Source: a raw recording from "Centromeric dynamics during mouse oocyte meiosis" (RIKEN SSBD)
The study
The collection holds confocal time-lapses of mouse oocytes in meiosis, on SUMO, PIAS ligases, Sgo2 and PP2A at centromeres, and on centromeric cohesion.

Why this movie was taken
It is one of several oocytes expressing mNeonGreen-PIAS1(dn)-CENP-C, filed with others expressing mNeonGreen-CENP-C alone, presumably the control. PIAS1(dn) is the dominant-negative C350S form of this SUMO ligase; CENP-C is a centromere protein, so the fusion is presumably meant to bring it to centromeres. Green is the fusion; magenta is H2B-mCherry (chromosomes). There is one fluorescence panel and no transmitted light. Each frame is a maximum projection of 10 planes 2.7 µm apart, so depth is lost and objects at different heights can overlap. The field is 30 µm (0.068 µm per pixel). There are 45 frames, about 20.1 min apart, from 0 to 882.5 min; short events can fall between frames. The stage at the first frame is not recorded, and no treatment time is given. Whole-field jumps are probably re-centring. Images are smoothed (gamma 0.8), with fixed contrast per channel; a weak channel can show mostly background. Bleaching is uncorrected.
Question the movie was meant to answer (inferred from the record): how do the chromosomes and the green fusion behave over time in an oocyte expressing PIAS1(dn) fused to CENP-C?

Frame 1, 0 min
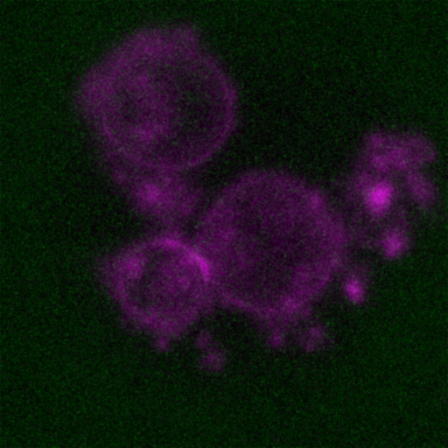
This is a fully grown mouse oocyte, probably still arrested in prophase I with an intact nucleus (germinal vesicle). H2B-mCherry chromatin forms shells around three round, chromatin-poor bodies about 6-10 µm across, almost certainly nucleoli, with looser clumps nearby. Individual condensed bivalents cannot be made out. The rims suggest the chromatin arrangement around nucleoli typical of oocytes nearing meiotic competence. The brightest compact spots and the arc on the smallest nucleolus are probably heterochromatin, including clustered pericentromeric repeats.

When such an oocyte resumes meiosis, the envelope breaks down, bivalents condense and align on a spindle, and separase cleaves arm cohesin so that homologues part. Pericentromeric cohesin normally survives, protected by Sgo2-PP2A, and holds sister chromatids together until meiosis II. PIAS1 is a SUMO ligase; fusing its C350S mutant to CENP-C should put an inactive ligase at centromeres, where it may block local SUMOylation and perhaps disturb cohesion or kinetochore function.

The fusion has not reached the centromeres yet. It shows no foci, and its faint signal is clearly weaker over the nucleus than in the surrounding cytoplasm, so it is apparently kept out by a nuclear envelope that must still be intact. In control oocytes of this collection CENP-C alone already marks centromeres at this stage, so binding sites exist; something about the fusion itself, perhaps its import or folding, probably keeps it away.

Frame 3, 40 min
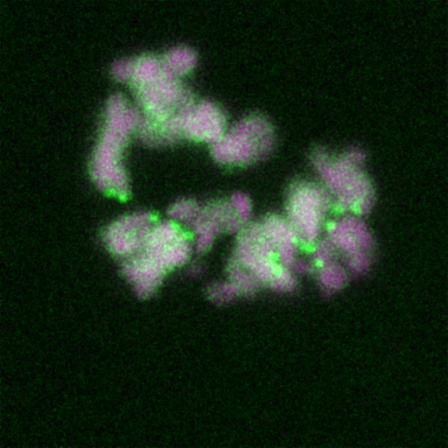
The oocyte has resumed meiosis, and its nuclear envelope has probably broken down by 20 min. By then the nucleolar shells have collapsed, H2B-mCherry chromatin has compacted into thicker, brighter masses, and the fusion is no longer weaker over the nuclear region than in the cytoplasm. By 40 min the masses have become stout bodies, probably condensing bivalents, though many still touch or overlap.

The fusion appears on chromosomes only between 20 and 40 min, once the cytoplasmic pool could mix with the nuclear contents. Loading therefore seems to follow envelope opening, with new translation or cell-cycle-regulated binding as possible contributors. Its bright foci, often paired or clustered at chromosome ends and edges, fit mouse telocentric centromeres and now support centromere targeting. It also coats the arms diffusely. CENP-C alone does the same just after envelope breakdown in control oocytes, so the coat probably comes from CENP-C binding chromatin loosely, or from excess protein, and need not involve the DNA-binding SAP domain of PIAS1. No effect on cohesion can be judged yet.

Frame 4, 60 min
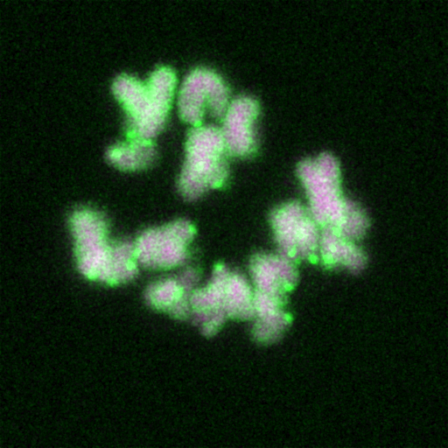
The oocyte is individualising its chromosomes. The touching masses of 40 min have resolved into short, smooth bodies with clear gaps, several V-, horseshoe- or rod-shaped as expected of bivalents held together by chiasmata. Condensin-driven compaction is the likely cause. Fewer than the expected 20 can be separated, because some still overlap.

The bivalents lie in a loose ring around a chromatin-free centre, with the group's overall width nearly unchanged, so they have rearranged rather than dispersed. Early microtubule assembly may be pushing them outward, as in other mouse oocytes, but the ring could also be inherited from the nuclear layout; microtubules are unlabelled.

The fusion has continued to accumulate, now outlining most arms as well as marking compact centromere foci. Some bivalents carry foci at opposite ends, as expected for homologous telocentric centromeres. The stronger arm coat means the fusion is not confined to centromeres, so any dominant-negative effect might not be either. Nothing yet shows premature loss of cohesion.

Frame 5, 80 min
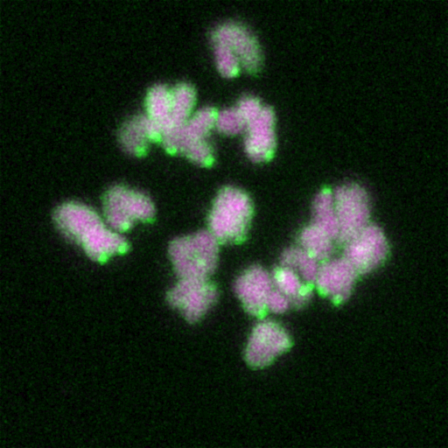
The oocyte's bivalents are moving apart and reshuffling, as expected in early prometaphase before stable biorientation. The group has widened from about 19-21 to 23 µm. One horseshoe-shaped bivalent now lies well outside the rest, while others project over the formerly empty centre. The 60 min ring was therefore transient, or partly an effect of projection. Growing microtubules and motors acting on arms and kinetochores probably drive this, but there is no metaphase plate or shared axis.

The arm coat of the fusion has thinned, so H2B-mCherry now dominates the chromosome bodies, while the terminal centromere foci remain bright. The arm build-up seen at 60 min has thus reversed. Bleaching alone should dim both pools, so weakly bound fusion is probably leaving the arms, perhaps through cell-cycle phosphorylation, while CENP-C anchors the rest at centromeres. Changes in depth could add to this.

V- and horseshoe-shaped bivalents with foci near their tips still look joined, giving no clear sign of early homologue separation.

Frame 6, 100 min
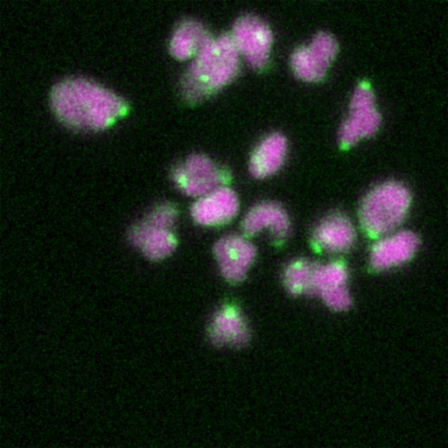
The oocyte's bivalents are still in unaligned prometaphase, but they have compacted and pulled clear of one another. The linked rods and V shapes of 80 min have become mostly short, rounded bodies with wide gaps, while the group has widened only slightly, from about 23 to 25 µm. Condensin-driven shortening is probably continuing, though bivalents turned end-on would also look rounder. About 17-18 bodies can now be distinguished, close to the 20 bivalents expected and far below 40 univalents, so most homologues are probably still joined.

Kinetochore orientation is mixed. One tapered bivalent has fusion foci at opposite ends, about 4 µm apart, as if stretched toward biorientation, whereas a large oval one and an arched one carry both foci on the same side. Attachments are therefore probably still being sorted.

The arm coat of the fusion has thinned further while centromere foci persist, supporting selective loss from arms.

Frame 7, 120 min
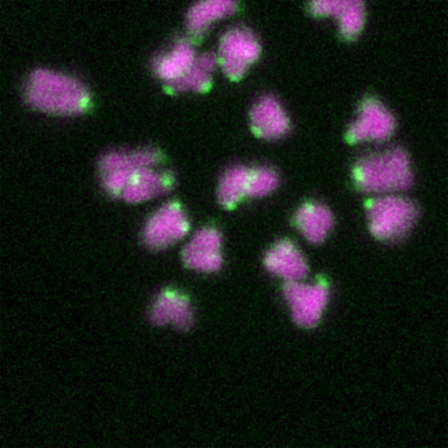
The oocyte's bivalents remain in unaligned prometaphase, but many now share an orientation, with centromeres inward and arms outward. The fusion's foci sit on the inner sides of the large outlying oval bivalent, the upper cluster, the stacked pair at one flank and several bivalents at the opposite edge. Kinetochores are probably being drawn toward a central microtubule mass while motors such as chromokinesins push arms outward, as described in other mouse oocytes. Depth projection makes the pattern approximate, and a few bivalents lie centrally.

No bivalent now shows the clear end-to-end stretch of the tapered one at 100 min. If the triangular bivalent nearby is the same one, its tension was not maintained, as expected while attachments are still unstable.

Roughly 18-20 bodies are distinguishable, two cut off by the field edge, so homologues are still probably paired. The fusion's centromere foci hold steady while its arm coat loses nearly another third relative to H2B-mCherry, so the loosely bound pool is still leaving the arms.

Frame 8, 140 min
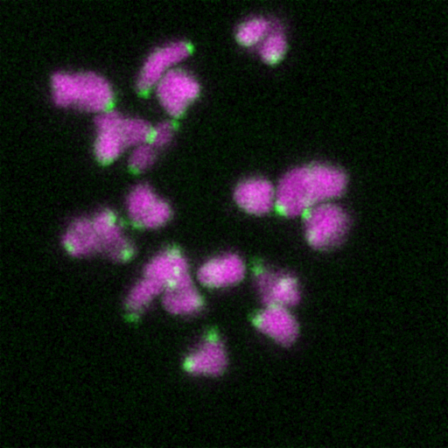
The oocyte remains in prometaphase, but some bivalents are now being pulled along their length, as expected when spindle forces act on opposed kinetochores. A slender rod near the outlying oval bivalent carries a fusion focus at each end, about 4 µm apart. It probably matches the rod cut by the field edge at 120 min, whose ends already seemed marked, so my statement then that no bivalent was stretched was too strong. In the lower group, one arm tapers to a focus, and several foci now project beyond the H2B-mCherry chromatin, suggesting traction on centromeres.

The centromeres-inward pattern has become less uniform. The bivalents have drawn together across one axis, from about 26 to 20 µm, but not clearly along the other, which may reflect the spindle reorganising or tilting. There is still no plate.

About 18-19 bodies can be estimated despite overlaps, so most homologues probably remain paired. The thin, dim pieces in the upper cluster could be stretched bivalents; separated homologues cannot be excluded.

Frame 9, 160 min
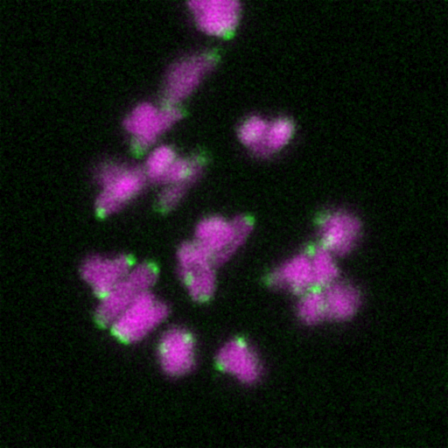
The oocyte's bivalents are increasingly being pulled from both ends, and several now share a direction of stretch, suggesting that bipolar spindle forces are taking hold. On one flank, slender bivalents carry fusion foci at opposite tips, about 4-5 µm apart, along roughly the same diagonal. At least two neighbours in the lower cluster follow that axis. Opposed kinetochore pulls resisted by chiasmata would produce this shape. Some of these bivalents are probably bioriented, although attachments themselves are not visible.

Progress is uneven. The two lowest bivalents still carry both foci on the same side, and the chromosomes remain scattered around a mostly open area with no plate. In other mouse oocytes, biorientation likewise takes hours of attachment correction.

The thin, dim forms flagged at 140 min now look more like stretched bivalents than separated homologues, since similar pieces span paired foci. About 17-19 bodies can be estimated despite overlap, so widespread loss of arm cohesion is unlikely. The fusion stays at centromeres.

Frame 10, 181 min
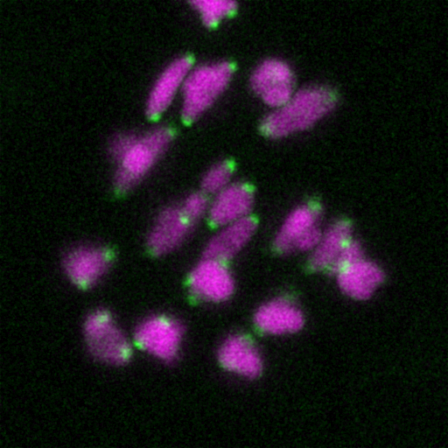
The oocyte's bivalents are now mostly coming under bipolar tension, and a common spindle axis has emerged. At least eight, across the upper flank, centre and right side, are stretched along roughly the same diagonal with fusion foci at opposite tips, about 3.5-5.5 µm apart; at 160 min only a few clearly were. Opposed kinetochore pulls along one bipolar spindle, resisted by chiasmata, would produce this, so biorientation is probably spreading as attachments are corrected.

Alignment lags behind stretching. Stretched bivalents remain scattered across the group rather than gathered in a plate, and some at the lower periphery are still compact, with foci on one side or, in one case, lying across the shared axis.

About 18-20 bodies are distinguishable, and most stretched ones carry foci at both ends, so arm cohesion and chiasmata are evidently holding under load. The fusion remains tightly centromeric, and nothing shows that it has prevented these kinetochores from attaching. A control oocyte with CENP-C alone, filmed the same day, showed comparable stretch along one axis at about 240 min, so no delay is apparent, though that is a single comparison.

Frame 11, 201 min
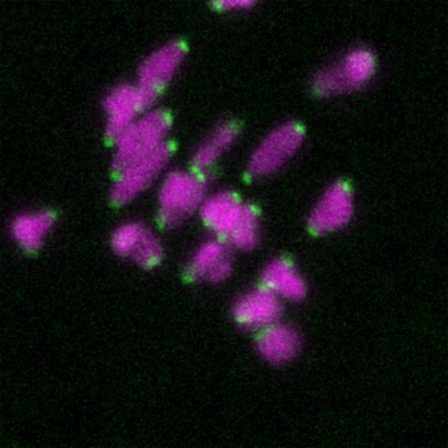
The oocyte has begun drawing its bivalents into line, the first hint of congression since they came under tension. On one flank, four stretched bivalents now lie side by side and roughly in register, with fusion foci about 5 µm apart along the shared diagonal. With several central and lower bivalents they form a loose band roughly perpendicular to that diagonal, as an early metaphase plate would. Balanced kinetochore pulls, probably helped by chromokinesin pushing on arms, could produce this.

The band is incomplete. The triangular bivalent at one side, another on the opposite side and one cut by the field edge remain well outside it, and part of the regrouping could reflect spindle rotation or projection. Some compact lower bivalents have foci roughly along the shared axis and arms bulging outward, so their one-sided foci need not mean faulty attachment.

About 18 bodies are distinguishable, and stretched bivalents still span two centromeric ends, so homologues appear to remain joined. The fusion stays concentrated at centromeres.

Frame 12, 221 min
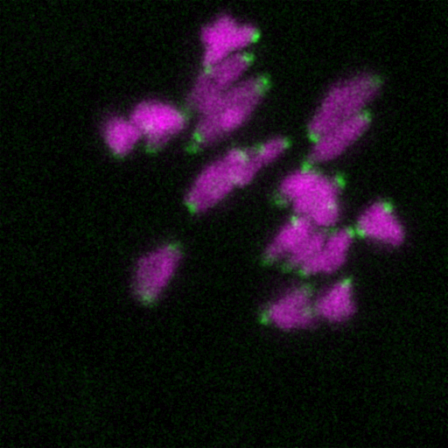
The oocyte is congressing its bivalents: the group has drawn together along the shared axis of stretch, from about 23 to 17 µm between the outermost centres, but has hardly changed across it (about 18 µm). Such selective narrowing fits forces moving bivalents toward the spindle equator better than simple spindle rotation, though tilt and projection could contribute. The early band of 201 min is therefore becoming more convincing, although it is still loose and one stretched bivalent lags well behind it.

Most bivalents now carry fusion foci along the common diagonal. In several compact ones at opposite margins of the band, the foci lie along that axis while arms bulge outward. This supports the 201 min reading that such bivalents can be bioriented, and resembles the prometaphase belt around the spindle described in other mouse oocytes.

About 16-18 bodies can be estimated through overlaps, and stretched bivalents still span two centromeric ends, so homologues remain joined. The fusion stays centromeric.

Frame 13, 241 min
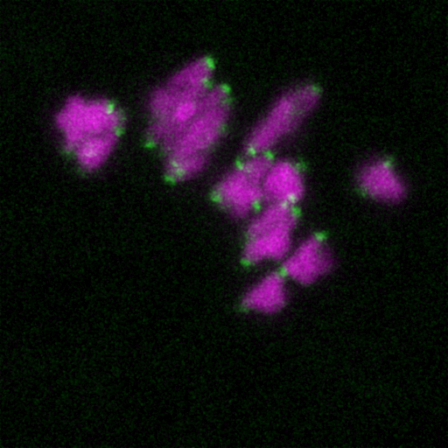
The oocyte is packing its bivalents more tightly toward the spindle equator, continuing congression. Along the shared stretch axis the outermost centres have closed from about 17 to 11-12 µm, while the span across it has stayed at about 18-19 µm. The bivalent lagging behind the band at 221 min no longer stands apart and has probably joined the central cluster, though its path was not captured. Balanced pulls on opposed kinetochores, with motors pushing on arms, could drive this; tilt may exaggerate it.

There is still no tight plate. The band has gaps, and a compact bivalent on the opposite side has moved about 2 µm farther from its neighbours. Its fusion foci still lie roughly along the axis, so it may be bioriented yet unbalanced, or displaced in depth.

One slender bivalent spans nearly 6 µm between foci without parting, so chiasmata appear to hold under tension. Overlap makes the count unreliable, and the fusion remains centromeric.

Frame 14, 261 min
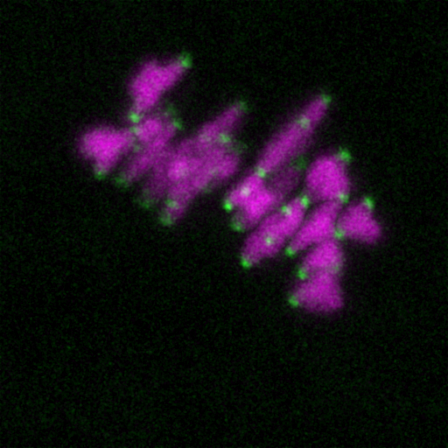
The oocyte has congressed its bivalents into a nearly continuous early metaphase I plate. Along the shared stretch axis, the outermost centres have closed further, from 11-12 to about 9 µm, while the band stays about 16-18 µm across. The compact bivalent standing apart at 241 min no longer does so. It has probably joined the band's end, so its displacement was correctable, although a projection change could exaggerate the move.

Most bivalents now lie side by side, with fusion foci facing opposite poles, as balanced kinetochore pulls would produce. Those at the margins remain compact, with arms bulging outward, fitting a belt around the spindle. The plate is still staggered, with some bivalents off its midline, so alignment is incomplete.

The longest rod spans about 6.5 µm between end foci, but an extra internal focus suggests a second bivalent may overlap it. Nothing shows homologues parting, and the fusion remains centromeric, so its presence has not prevented biorientation or congression.

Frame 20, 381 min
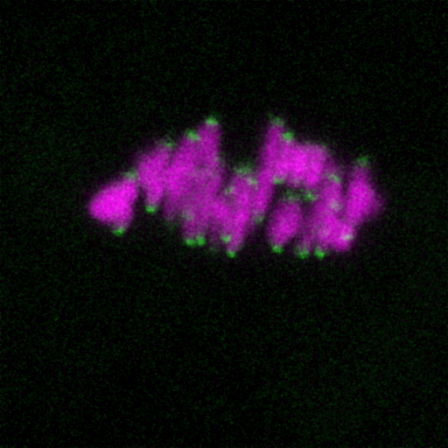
The oocyte has refined its loose band into a more compact metaphase I plate, but through repeated loss and recovery of alignment. At 281 min one bivalent stood clear of the band's end; at 301-321 min a compact bivalent sat well off to one pole side while the band itself loosened. By 341 min rods still projected from both sides, and no isolated bivalent remains at 381 min. Kinetochore pulls and pushing on arms were probably still being balanced, so the 261 min plate was less settled than I suggested. Outermost centres now lie about 5-6 µm apart along the stretch axis, against 9 µm then, although some stagger persists.

Both plate and stretch axis have turned by roughly 30°, mostly after 321 min, as if the spindle, or the whole oocyte, rotated as a unit.

Fusion foci now mark both pole-facing sides, with no gap opening between homologues. Anaphase has not begun, and chiasmata appear to hold under sustained tension.

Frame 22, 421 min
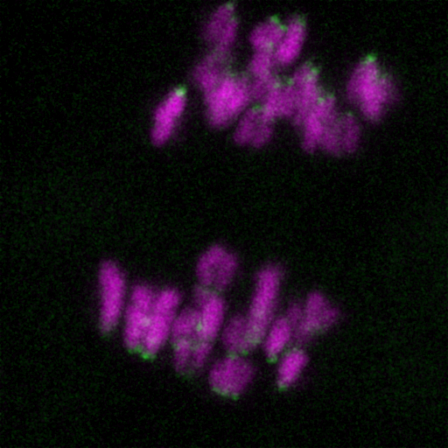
The oocyte has entered anaphase I: its homologues have parted into two sets about 16 µm apart, centre to centre. At 401 min there was still no gap, but bivalents projected farther poleward, widening the outermost tip span from about 9 to 12-13 µm. This could be late stretching, renewed misalignment or the onset of separation. Complete division by 421 min implies that APC/C activated separase, which cleaved arm cohesin and released the chiasmata.

In both sets, most fusion foci lie poleward with arms trailing, as kinetochore-led movement would produce. No chromatin lies in the gap, so no lagging chromosome or bridge is apparent. The sets are ragged, however, suggesting unequal progress or uneven release.

Several chromosomes carry closely paired foci at their leading ends, consistent with co-oriented sisters still joined pericentromerically. Overlap prevents a reliable count, so early sister separation cannot be excluded. The fusion therefore did not block homologue segregation; whether it weakens sister cohesion becomes testable from here.

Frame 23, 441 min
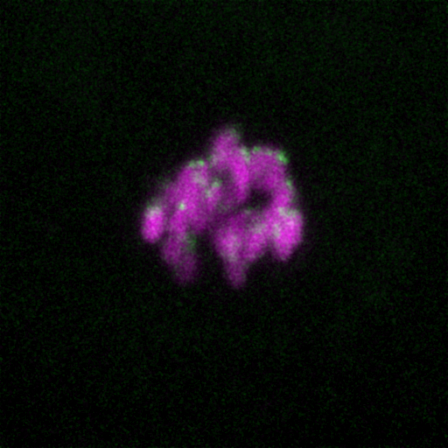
The oocyte has probably moved into late anaphase or telophase I, with one homologue set now drawn into a compact mass. Only one cluster is in view, about 11 µm across, against roughly 16 µm for either set at 421 min. Many fusion foci line one margin while arms trail from the opposite side, which best matches the set whose centromeres faced that way. Kinetochores converging on a spindle pole as the chromosomes pack together would produce this.

The partner set has probably passed beyond the field, helped by re-centring. The chromatin-free space on the trailing side is now over 10 µm, against about 6-7 µm between the sets before, so spindle elongation is likely. A turned spindle stacking both sets in depth is less likely but not excluded. Polar body extrusion cannot be confirmed, nor whether this is the oocyte's set or the polar body's.

The fusion keeps its centromere foci but is also returning to the arms: its diffuse signal relative to H2B-mCherry has about doubled since 421 min, more than packing alone should produce. Falling CDK1 activity at meiosis I exit could let CENP-C rebind chromatin. Crowding hides whether sisters remain paired. No chromatin trails into the space behind, so no bridge is apparent.

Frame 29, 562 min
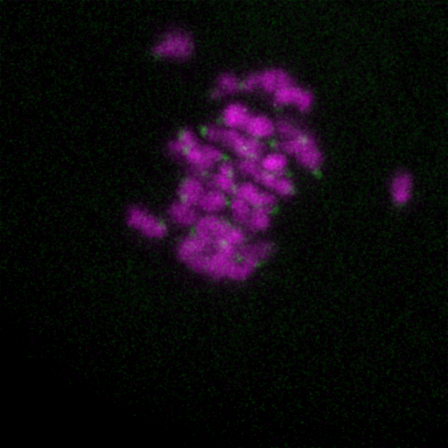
The oocyte has left anaphase/telophase I and probably entered meiosis II, and on the way its sister chromatids appear to come apart. The set first packed into a compact arc with fusion foci on its convex, presumably poleward edge (461 min), rounded up by 481 min and loosened by 501 min. The fusion's renewed arm coat peaked at 461-481 min and was gone by 501 min. A control oocyte with CENP-C alone shows a similar coat in the compact stage after meiosis I, so it is not an effect of PIAS1(dn).

The detached bodies at 481-501 min each hold about 5% of the visible H2B-mCherry and at least two foci, as one of 20 intact sister pairs should. From 521 min, when the set scattered over about 20 µm, isolated bodies hold only about 3%, and many show a single focus. By 562 min most chromosomes have regathered into a loose group about 14 by 10 µm, but three rods 2-3 µm long remain apart. Single chromatids explain this best; in the control, meiosis II bodies hold about 5% with two or more foci. Without Sgo2, mouse oocytes likewise part homologues normally and then lose sister pairing (PMC5612927). That the fusion acts this way is an inference, since cohesin and Sgo2 are unlabelled.

Centromere foci have dimmed, through bleaching or loss.

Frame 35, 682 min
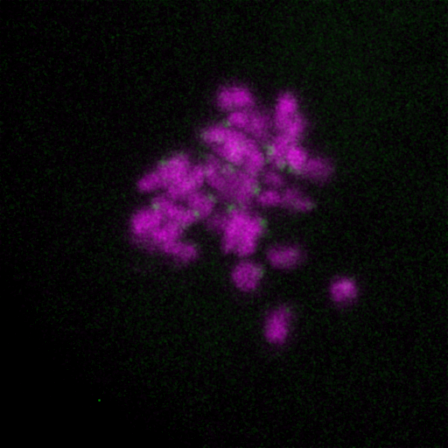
The oocyte is still failing to hold its chromosomes in a metaphase II plate, about 260 min after homologues parted. They gathered into an elongated, band-like group at 602 min, but it broke open by 622 min, and single chromosomes strayed on changing sides through 662 min. By 682 min a loose group about 14 by 12 µm remains, with four small bodies outside it. The regathering at 562 min was therefore not lasting progress.

Repeated capture and loss fits single chromatids, which lack a sister to resist pulling and so cannot biorient stably. The strays support this: most are 2-3 µm long, hold about 3% of the visible H2B-mCherry rather than the 5% expected of a sister pair, and show one fusion focus. Early loss of pericentromeric cohesion is therefore the likeliest reading. Faulty kinetochores, a disorganised spindle or light damage could add to the disorder, and overlap still prevents a full count.

The rounded mass at one end of the group at 562 min has opened into separate lobes, so it was probably clustered chromosomes and not polar-body chromatin. The fusion remains in faint foci, many facing the group's interior.

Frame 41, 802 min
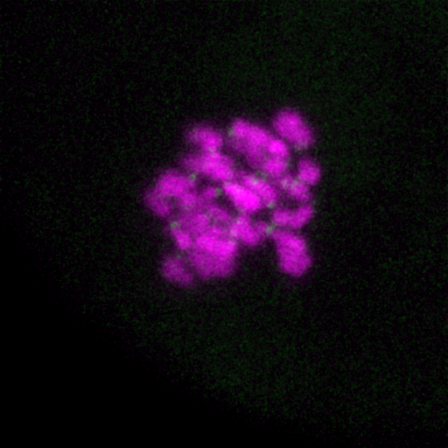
The oocyte continues to lose and recapture chromosomes, but ends this interval with all visible chromosomes in one group and still no clear metaphase II plate. Strays appeared on the opposite side by 702 min. From 722 to 762 min single rods lay 12-15 µm from the group's centre on roughly opposite sides, as expected near the two poles of a spindle. By 742 min the main group formed a loose band, about 13 by 8-9 µm, roughly across that line, suggesting bipolarity despite incomplete congression.

One stray was gone from view by 782 min and the other had moved closer. At 802 min the group is rounded, about 12 µm each way, with no outliers. Recapture is likely, though departure from the imaged depth is possible; earlier regatherings did not last.

Two kinds of rod carried a single terminal fusion focus. At 742 min some on the group's flanks pointed it outward, as chromatids pulled poleward would, whereas both far strays pointed it back toward the group. Kinetochores still tethered to the spindle, or leading a return, could explain the second kind; the stray that had moved closer by 782 min also had its focus toward the group. Fusion foci now lie mostly within the group, faint but still centromeric. An end-on spindle could hide a plate, and overlap still prevents counting.

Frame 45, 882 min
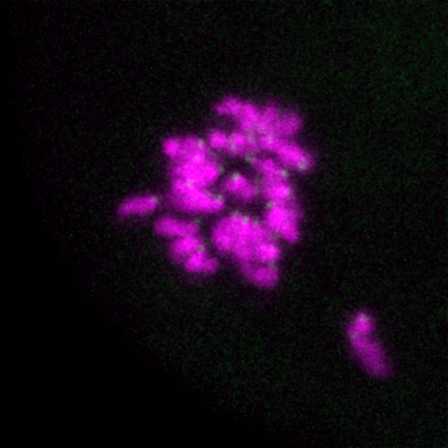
The oocyte comes closest to a metaphase II plate in this interval, yet still cannot keep every chromosome in it. Strays had reappeared by 822 min, the group narrowed into a band by 842 min, and by 862 min it measured about 12-13 by 7-8 µm, with many chromosomes parallel across it but strays on opposite sides.

By 882 min the band has become a ring with fusion foci mostly facing inward, as a chromosome rosette around a spindle seen partly end-on would look; a control oocyte with CENP-C alone forms a similar rosette in meiosis II. Spindle rotation is therefore likely, though genuine loosening is possible.

The two remaining strays carry their visible foci toward the group, as the far strays at 742 min did, perhaps because kinetochores lead them back. The inner one holds about 3% of the visible H2B-mCherry, as a single chromatid would. The outer one, about 4.5 µm long, holds 4-5% and could be a sister pair or two overlapping chromatids.

No second anaphase occurs. Persistent misalignment after successful homologue segregation is best explained by premature sister separation. In the control, the meiosis II bodies stay in one group without strays in the frames available. A full chromatid count and more oocytes are still needed.

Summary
In meiosis I, chiasmata and arm cohesion hold homologues together against spindle pull; pericentromeric cohesion must then keep sister chromatids paired for meiosis II. This oocyte began with H2B-mCherry chromatin around nucleoli and the fusion kept out of the nucleus (0 min). It resumed meiosis by 20 min, and by 40 min the fusion was on centromeres and, diffusely, on arms. The arm coat peaked around 60 min and then thinned. Bivalents individualised and lay unaligned at 80-140 min. They came under bipolar tension at 160-181 min and congressed at 201-261 min, but alignment was lost and regained before a compact plate formed at 381 min. Homologues had separated by 421 min, with most centromeres leading and no bridge visible, implying separase had cleaved arm cohesin. One set left the field; the other packed together at 441-461 min, as the fusion briefly recoated the arms, and scattered by 521 min into bodies mostly too small for sister pairs. From then to 882 min chromosomes regathered and strayed repeatedly, reaching band or ring arrangements but never keeping every chromosome stably aligned. No second anaphase occurred.

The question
The movie answers most of this. The fusion marks centromeres from 40 min onward, dimming later, and this oocyte still bioriented, congressed (181-381 min) and separated its homologues (401-421 min), so the fusion did not block meiosis I here. Sister pairing then failed. Detached bodies held about 5% of the visible H2B-mCherry at 481-501 min, as one of 20 sister pairs should, but from 521 min a median of about 3%, usually with a single focus, as single chromatids would. In the one CENP-C-only control of three examined that divided, meiosis II bodies held about 5% with two or more foci and stayed in one group. Two other PIAS1(dn)-CENP-C oocytes also scattered small bodies. Loss of Sgo2 gives the same sequence (PMC5612927). The movie does not show the mechanism: SUMOylation, Sgo2 and cohesin are unlabelled, chromatids cannot all be counted, the oocytes are few, and spindle or kinetochore defects could contribute.

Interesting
1. The fusion coats chromosome arms twice, at 40-100 min and again at 441-481 min, while centromere foci persist. CENP-C alone does this too, so a loosely bound CENP-C pool is the likely source. Both coats fall when CDK1 activity should be low or rising, so phosphorylation may release it. The pattern is fairly certain, its cause is not. FRAP and CDK1 inhibition would test it.

2. Far meiosis II strays usually face their focus toward the group: 14 of 23 sightings beyond 9 µm, with 2 outward. Rods nearer the group point either way. A chromatid being pulled poleward should lead with its kinetochore outward, so far strays may be tethered back to the spindle or returning. Confidence is moderate, since sightings repeat the same bodies in projection. Faster 3D imaging with labelled microtubules would help.

3. From about 541 min the faint background of the fusion ends at a curved edge, 9-14 µm from the group's centre, with a fitted radius of about 20-30 µm. Where transmitted light exists in other oocytes, a similar fade lies near the cell edge. The curve is probably too broad for a polar body, so this set is likely the oocyte's own, near the cortex. Confidence is moderate; a membrane dye would settle it.

